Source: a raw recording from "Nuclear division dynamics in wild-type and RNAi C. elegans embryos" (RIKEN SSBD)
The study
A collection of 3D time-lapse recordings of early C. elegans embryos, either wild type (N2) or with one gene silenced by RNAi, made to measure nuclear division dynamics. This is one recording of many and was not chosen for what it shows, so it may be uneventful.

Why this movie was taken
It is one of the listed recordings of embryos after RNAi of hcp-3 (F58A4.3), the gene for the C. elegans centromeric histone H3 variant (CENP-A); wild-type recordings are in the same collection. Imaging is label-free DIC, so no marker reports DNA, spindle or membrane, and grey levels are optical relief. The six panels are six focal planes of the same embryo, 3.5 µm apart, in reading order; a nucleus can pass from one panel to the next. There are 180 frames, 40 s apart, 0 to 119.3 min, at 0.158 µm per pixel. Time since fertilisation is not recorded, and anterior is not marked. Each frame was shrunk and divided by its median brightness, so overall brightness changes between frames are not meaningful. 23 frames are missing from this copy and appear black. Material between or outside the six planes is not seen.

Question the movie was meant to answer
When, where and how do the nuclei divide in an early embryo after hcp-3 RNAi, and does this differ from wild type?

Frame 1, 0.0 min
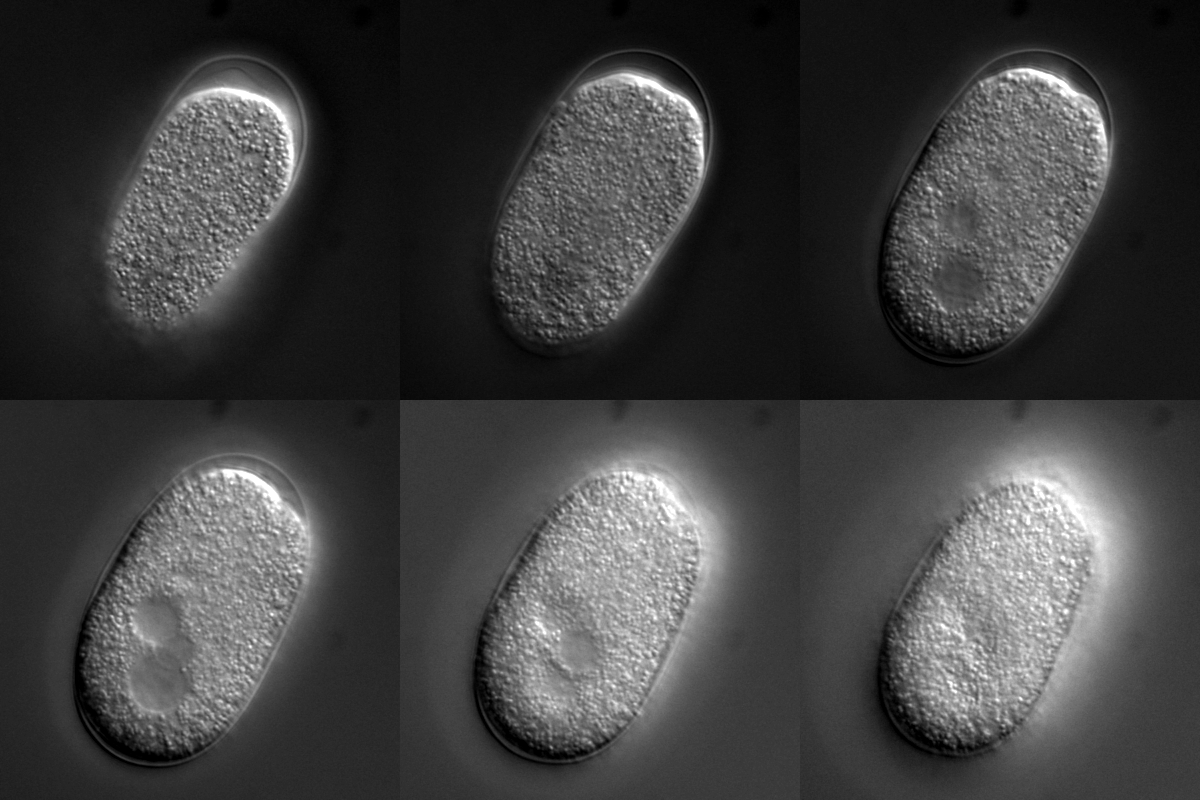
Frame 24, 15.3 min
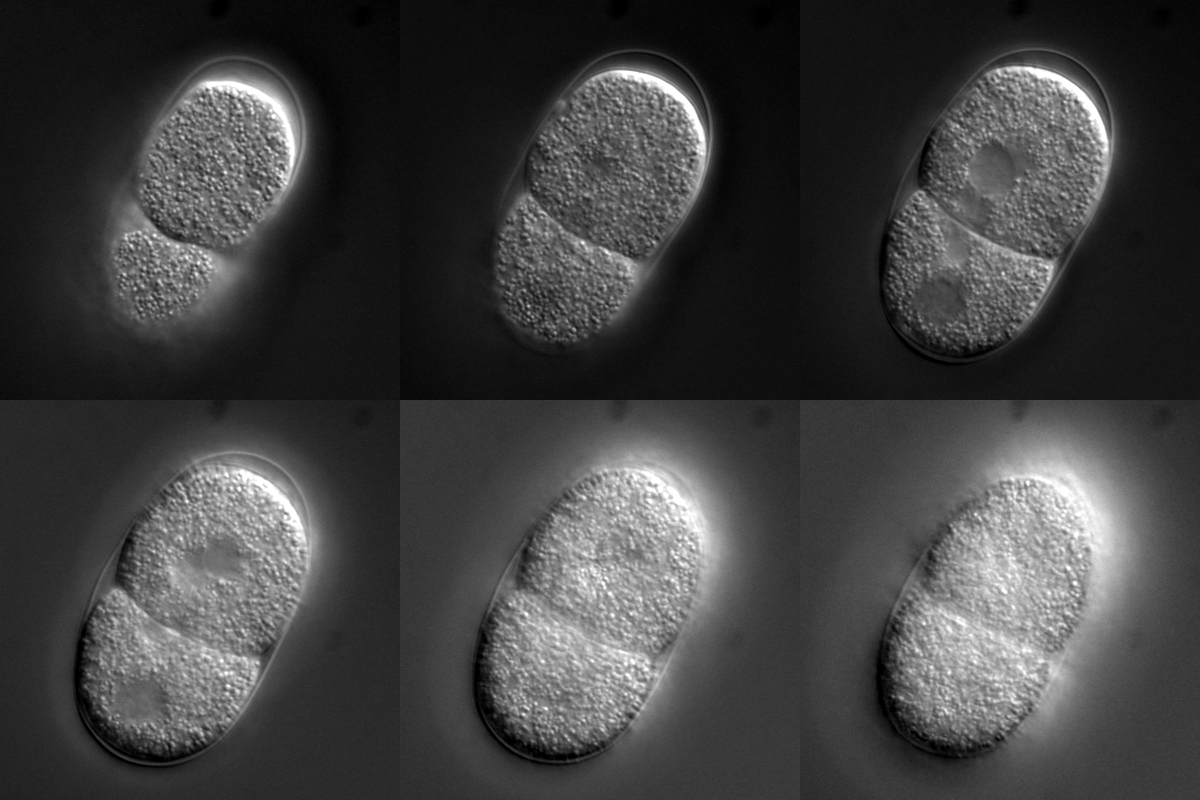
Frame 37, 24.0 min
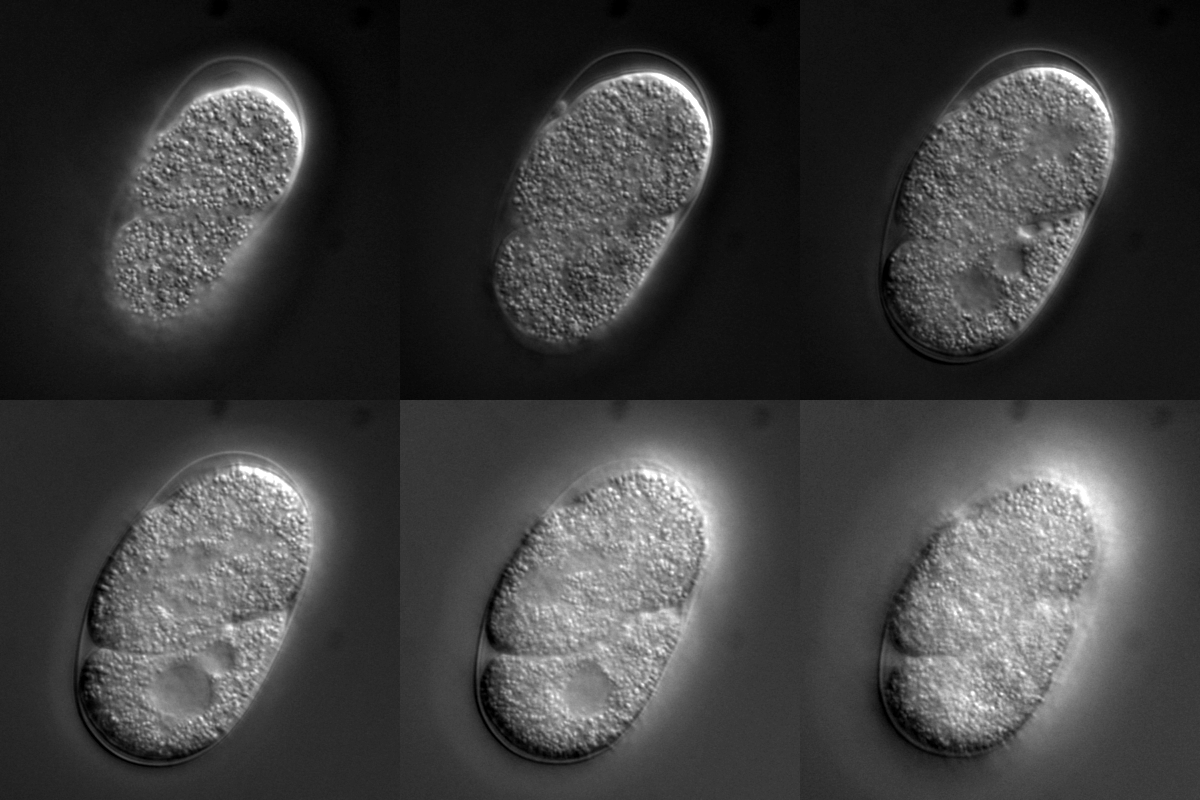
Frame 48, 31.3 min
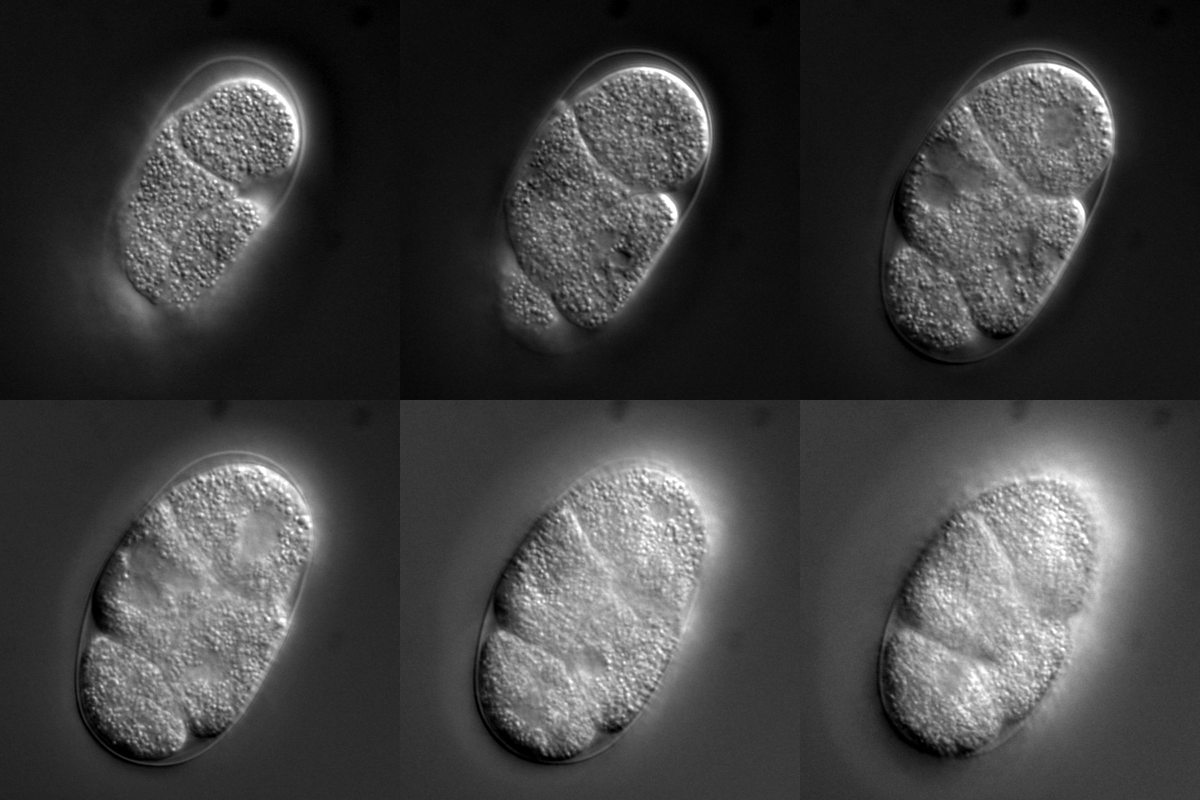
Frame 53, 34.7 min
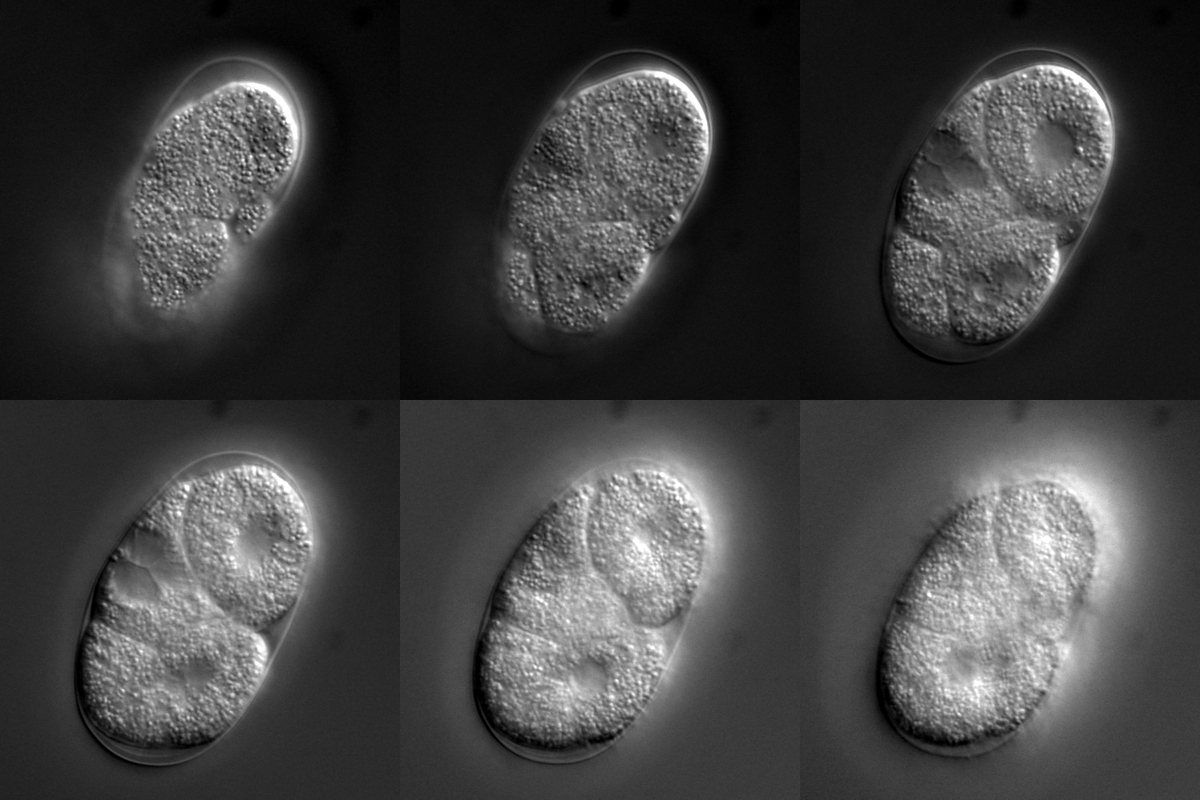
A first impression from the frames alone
Three pronucleus-sized discs in the zygote instead of two. Seen: two smooth discs nearly touch in planes 3-4, and a further disc lies beside and between them in plane 5; by 2.7 min discs spread over three centred planes. The notes report only two pronuclei in two wild-type embryos and a second hcp-3 embryo. Inference: a split or extra maternal nucleus, perhaps from failed polar-body extrusion, though C. elegans meiosis is reported to tolerate CENP-A loss. If real, the embryo began with abnormal ploidy, and some later irregular nuclei need not come from mitotic CENP-A loss. With 3.5 µm plane spacing, one pronucleus seen twice is the main alternative.

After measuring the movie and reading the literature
One worm zygote starts with three nuclei
In one of six filmed worm embryos, one of two depleted of the centromere protein CENP-A, three nucleus-like bodies are seen before the first division instead of the usual two; what caused this is untested.

What is missing first: no DNA or sperm marker, no film of meiosis, no full polar-body count, and only two hcp-3 embryos. The origin and cause of what follows are therefore untested.

A C. elegans zygote normally holds two nuclei before its first division, one from the egg and one from the sperm. One of the six embryos examined, one of two after hcp-3 (CENP-A) RNAi, holds three nucleus-like bodies. The other hcp-3 embryo and four wild types hold two. At 1 of 2 against 0 of 4, this says nothing about whether the RNAi caused it.

The first reader feared that one nucleus had been counted in two planes. In frames 1 and 2 three outlines share a single unaveraged plane as a trefoil, so neither plane spacing, motion during the stack, projection nor averaging made the third. Frame shrinking and brightness scaling act on the whole frame and could not add one disc. Local texture, low inside nuclei, is deepest for the third body in plane 5 in all five frames, about 6 µm to the side of its neighbours in frame 1. Three spheres fit better than two freely shaped ellipsoids in 5 of 5 frames, and in 0 of 5 control movies; the margin shrinks from about 0.034 to 0.015 as the bodies press together. A thin neck joining the two smaller bodies thus remains possible. The third body is also smaller than the first reader said, about a third of the largest by volume.

It precedes the first mitosis, so a mitotic error in this embryo did not make it. The first spindle looks bipolar, which argues against a second sperm bringing centrosomes. In frames 1-4 the two smaller bodies add up to 0.78-0.87 of the large one, as if one maternal set were divided between them. But the figure is 1.13 in frame 5 and control pairs span 0.72-1.0, so this is weak support. A retained second polar body is nearly as likely: only one probable polar body was found.

No source paper is attached, and the record is silent. The kind of event is known: after gna-2 loss an unextruded second polar body often migrates to meet the pronuclei (PMC1635065). What is left as new is one occurrence in an hcp-3 RNAi embryo. A sporadic meiotic error is a sufficient explanation. The practical point is modest: later irregular nuclei in this recording should not be credited wholly to mitotic CENP-A loss, because the embryo was probably abnormal before its first mitosis.

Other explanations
1) One pronucleus seen twice (about 3%): excluded by three outlines in one plane, the 5.6-6.1 µm sideways offset, and three spheres beating two free ellipsoids in 5 of 5 frames against 0 of 5 controls.
2) One lobed maternal nucleus with a thin neck between planes (about 8%): not excluded; A and C touch by frames 4-5, where the margin over two ellipsoids is small (0.015-0.017).
3) Clear vacuole, not a nucleus (about 4%): C moves with the pronuclei and no separate disc was seen at its place by frames 8-10, but there is no DNA marker.
4) Polyspermy or split paternal nucleus (about 8%): bipolar first spindle argues against a second centrosome pair; a split sperm nucleus would not show one.
5) Other or unknown origin of a real nucleus (about 7%).

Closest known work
Nearest opened: PMC1635065. After gna-2 loss polar bodies are not extruded and the unextruded second polar body often migrates to meet the pronuclei; stray chromatin also occurs. Same: a third chromatin body joining two pronuclei. Differs: eggshell gene, labelled histone, retained polar body seen directly. Left as new: only that such a third nucleus-like body occurs in one hcp-3 RNAi embryo.
PMC8714079 (opened): phosphosite mutants of KNL-2, the CENP-A loading factor, show meiotic anaphase bridges; no extra pronucleus in the passages read.
PMC7571700 (opened): CLS-2 loss frequently blocks polar-body extrusion; no three-pronucleus count in the passages read.
PMC4412405 (opened): sep-1 RNAi gives failed meiotic segregation, extra chromosomes and no polar bodies.
PMC10329006 (opened): kinetochore components in oocyte meiosis; cites Monen 2005 on CENP-A in meiosis and mitosis (not opened; from memory, CENP-A is largely dispensable in meiosis, which speaks against a causal link).
PMC10156168 (opened): PLK-1 in oocytes; nothing relevant found. PMC2265476 (opened): pleiotropy of RNAi defects; no hcp-3 passage returned.

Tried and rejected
Seen-twice, lower-cap and motion explanations were tested and rejected. A first fit put a sphere on background outside the embryo, so a mask was added. The ellipsoid test first used one start and two controls; it was repeated with other starts on five frames and five controls, with the same verdict and smaller margins in frames 4-5. The other4 frame 2 false third sphere was rejected on refitting. Several control frames with touching or dissolving pronuclei (other4 frame 4, other5 frame 2, other6 frame 3) could not be resolved even into two spheres, so they do not count as controls. Polar-body counting was inconclusive. Two-cell nuclei are multiple and irregular but cannot be traced to C. The last search was refused for lack of searches.

